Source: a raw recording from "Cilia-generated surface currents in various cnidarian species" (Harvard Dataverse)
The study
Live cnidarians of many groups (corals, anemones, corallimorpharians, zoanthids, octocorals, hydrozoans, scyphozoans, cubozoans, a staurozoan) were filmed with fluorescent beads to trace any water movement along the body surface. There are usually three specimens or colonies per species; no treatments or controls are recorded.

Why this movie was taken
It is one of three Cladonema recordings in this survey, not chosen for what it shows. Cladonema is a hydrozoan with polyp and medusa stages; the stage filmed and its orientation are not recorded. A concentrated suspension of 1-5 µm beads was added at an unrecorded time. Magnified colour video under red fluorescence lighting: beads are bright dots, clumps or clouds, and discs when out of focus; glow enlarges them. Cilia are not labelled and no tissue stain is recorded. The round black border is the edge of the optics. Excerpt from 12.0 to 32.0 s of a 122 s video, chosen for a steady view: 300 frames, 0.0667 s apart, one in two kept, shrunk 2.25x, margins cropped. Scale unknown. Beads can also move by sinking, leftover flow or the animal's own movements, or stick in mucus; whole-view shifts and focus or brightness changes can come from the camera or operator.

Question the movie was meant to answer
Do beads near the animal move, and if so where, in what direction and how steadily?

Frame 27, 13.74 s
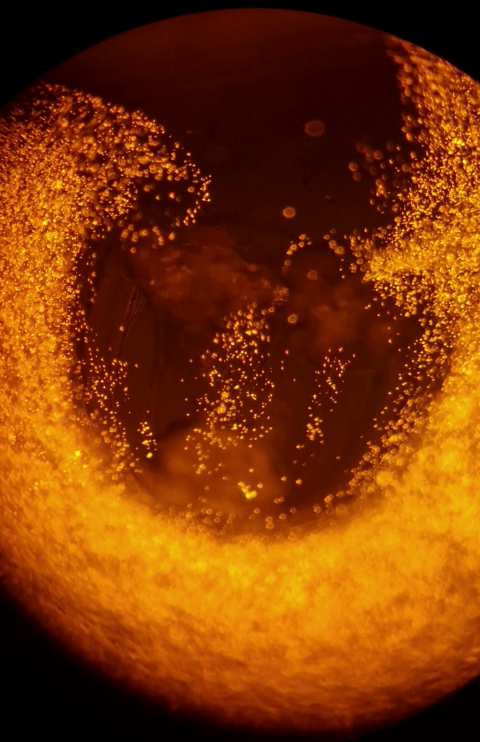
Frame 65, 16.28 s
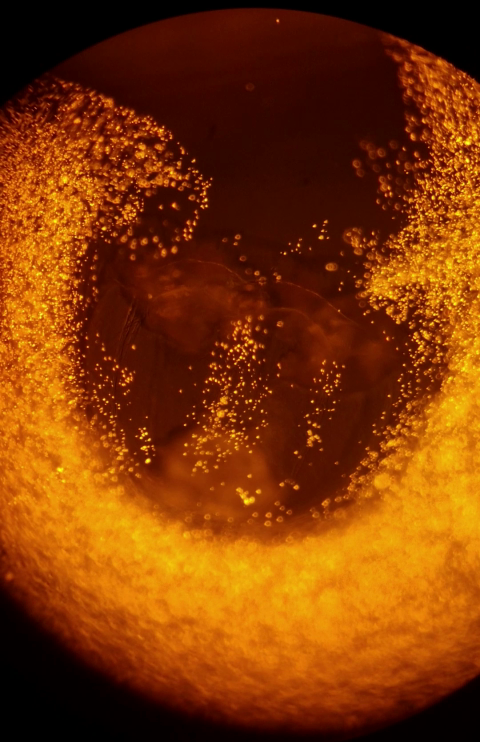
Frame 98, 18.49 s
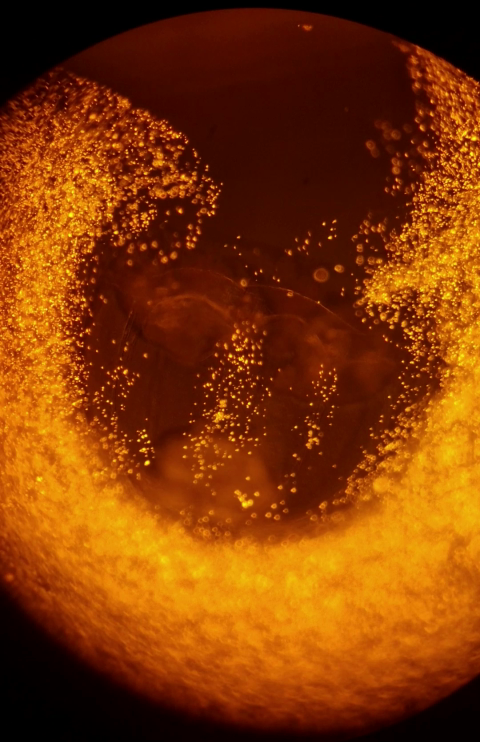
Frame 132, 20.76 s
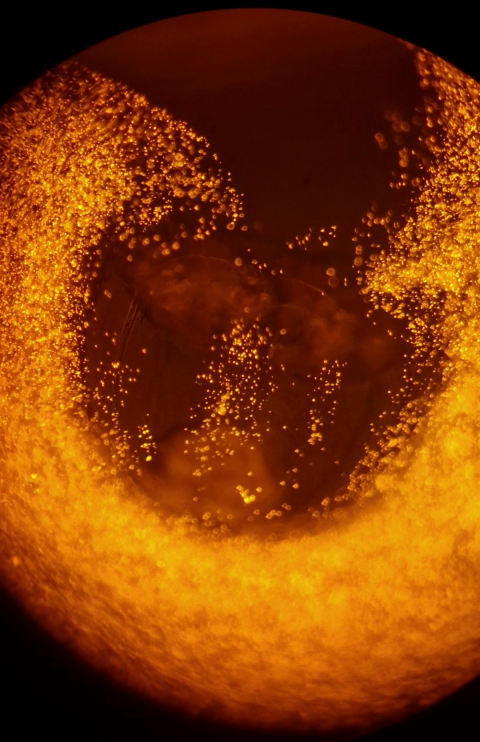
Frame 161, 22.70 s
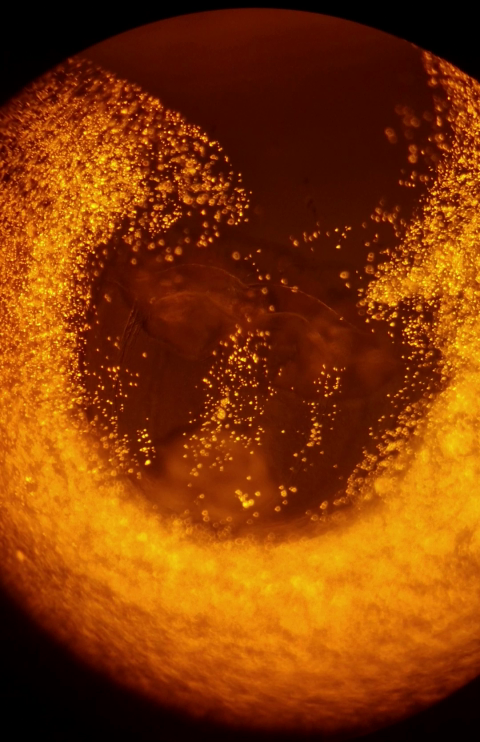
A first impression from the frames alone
The bell is held shortened after a stroke before recovery begins. Seen: after the first stroke the margin hardly moves from about 14.1 to 15.4 s, and after the fourth it hardly moves from about 21.4 to 22.7 s. It then creeps outward for many seconds. Between these, strokes two and three add further shortening. Known: passive elastic recoil is normally fastest just after muscle relaxes, and refilling can take well under a second in some trachymedusae (PMC8180259). A plateau followed by slow recovery therefore does not fit simple mesogleal springback. Inference: muscle tone may persist and hold the bell partly contracted (for example in radial or smooth muscle, in a mild protective posture), or the bell may be mechanically restrained. A pulse-induced tilt that relaxes slowly is the main rival, because the marginal arcs sharpen and fade along with the length changes.

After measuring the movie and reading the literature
Jellyfish recovers slowly after strokes, cause unsettled
In one tiny jellyfish the whole body, not just the bell rim, is displaced by each swimming stroke, pauses, and then drifts back over seconds; a single view cannot show whether the bell is truly held short or has only tilted, though tilting is the likelier reading.

The key test, a second view or a true depth measure, cannot be run on this excerpt, so real shortening and tilt are not separated. What follows concerns one medusa and four strokes.

The medusa lies with its bell opening towards the top of the view. Each of its four strokes shifts the marginal masses towards the apex. In three of four the shift reaches a turning point and reverses; the second is cut short by the third. The two plateaus named by the first reader are there: after stroke 1 the left mass changes 1 to 2 pixels over frames 32-52, following a jump of about 30, and after stroke 4 it is flat over frames 142-161 before a return lasting to the end. The apex, bead strip and fibres share that time-course, so the pause belongs to the whole body. A slow outward drift was running before stroke 1.

Tilt is the leading reading. The apex recoils. In the lower bell, beads at the sides close to the bell moved less than mid-bell beads at the same height in 15 of 16 comparisons across the four strokes, and in 8 of 8 during recovery. Movement in the main strip changes only 0.1 to 2 pixels per 100 with height, where uniform shortening to match the masses would need about 10. Margin lines come into view and fade. A decaying push followed by a slow return drift would produce a pause without muscle tone.

Several measurements go the other way. The strip gradient differs from zero in strokes 1 and 3 and in recovery, in the direction of real shortening. The right strip moves more near the margin than near the apex in 4 of 4 strokes. In the upper bell the comparison with the sides is mixed, and reversed for outer right beads in both recovery spans; the outward fading could be dragged suspension. The masses also drew together by about 4% in stroke 1. The mid-bell beads low in the view overlie the central mass, so organs moving on their own could mimic depth.

One of two other movies shows a similar slow return clearly, with some later change in eye-spot spacing; the other is weak. Neither tests bell length.

Projection of a tilting body onto one view could have produced the apparent length plateau. The excerpt starts during recovery and ends before it finishes, so the resting length is unknown, and the frame rate may be off by a quarter. Cause and mechanism are untested.

The nearest opened paper, PMC8180259, measures bell diameter and reports strokes before full refilling within fractions of a second. No stroke kinematics were found in the passages read of the source paper. A second-scale pause in Cladonema was not found in print, but its meaning is open and its interest low.

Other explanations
Independent movement of inner or marginal parts (manubrium, tentacle bulbs drawn inward at the rim): about 20%. For: masses moved 32 px in stroke 1 while fibres at nearly the same height moved 11 px; the lower mid-bell beads overlie the central mass. Against: apex, strip and fibres share the time-course.

Sustained muscle tone holding real partial shortening: about 15%. For: right-strip height gradient in 4 of 4 strokes, strip gradient in strokes 1 and 3, about 4% narrowing between masses. Against: gradients are several times too small for the mass shift; nothing here measures muscle activity.

Restraint by dense bead suspension or mucus slowing true refilling: about 12%. For: surrounding cloud moves with the bell. Against: same size mismatch; restraint not observed directly.

Camera, focus or duplicated frames: about 2%. Against: static black corner, no repeats, displacement varies by region.

Mixtures or other: about 6%.

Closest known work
PMC8180259 (opened, passages), nearest: trachymedusa bell diameter over time; contractions 120-434 ms, refilling similar in one species and incomplete at 420 ms in another; new strokes often before full refilling. Same: strokes that stack before recovery. Differs: diameter, other genera, sub-second. Left as new: only a second-scale pause and many-second return in apparent length of one Cladonema.
PMC6784291 (opened, passages): Eutonina pulses, refills and quickly returns to zero speed. Differs: free swimming, no slow return.
PMC13111671 (opened, passages): source; no kinematics.
PMC3577916, PMC6714968, PMC6417081 (not opened; abstracts): cubomedusan turning; Cladonema growth and tentacles.

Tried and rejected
Contrast of the left mass as a depth readout: 2.7-3.2, indecisive. Bead blur radius in the two groups: 2.92 vs 2.76, indecisive. My first middle-versus-side test used outer side beads and only strokes 1 and 4; repeated in all four strokes and two recoveries by distance from the bell, it holds near the bell in the lower half and is mixed in the upper half, so the tilt probability was lowered from 65% to 45%. The constant offset of the fast bead group near the apex may reflect the manubrium and is not decisive. A brief right-strip sideways shift at stroke onset (about 1.5 px) is outward, not inward, and unexplained. The right-mass track that slipped at frame 114 was replaced; several tracks in the other movies slipped. Searches for crumpling muscle, slow relaxation and righting gave nothing closer; the search covers open papers only.

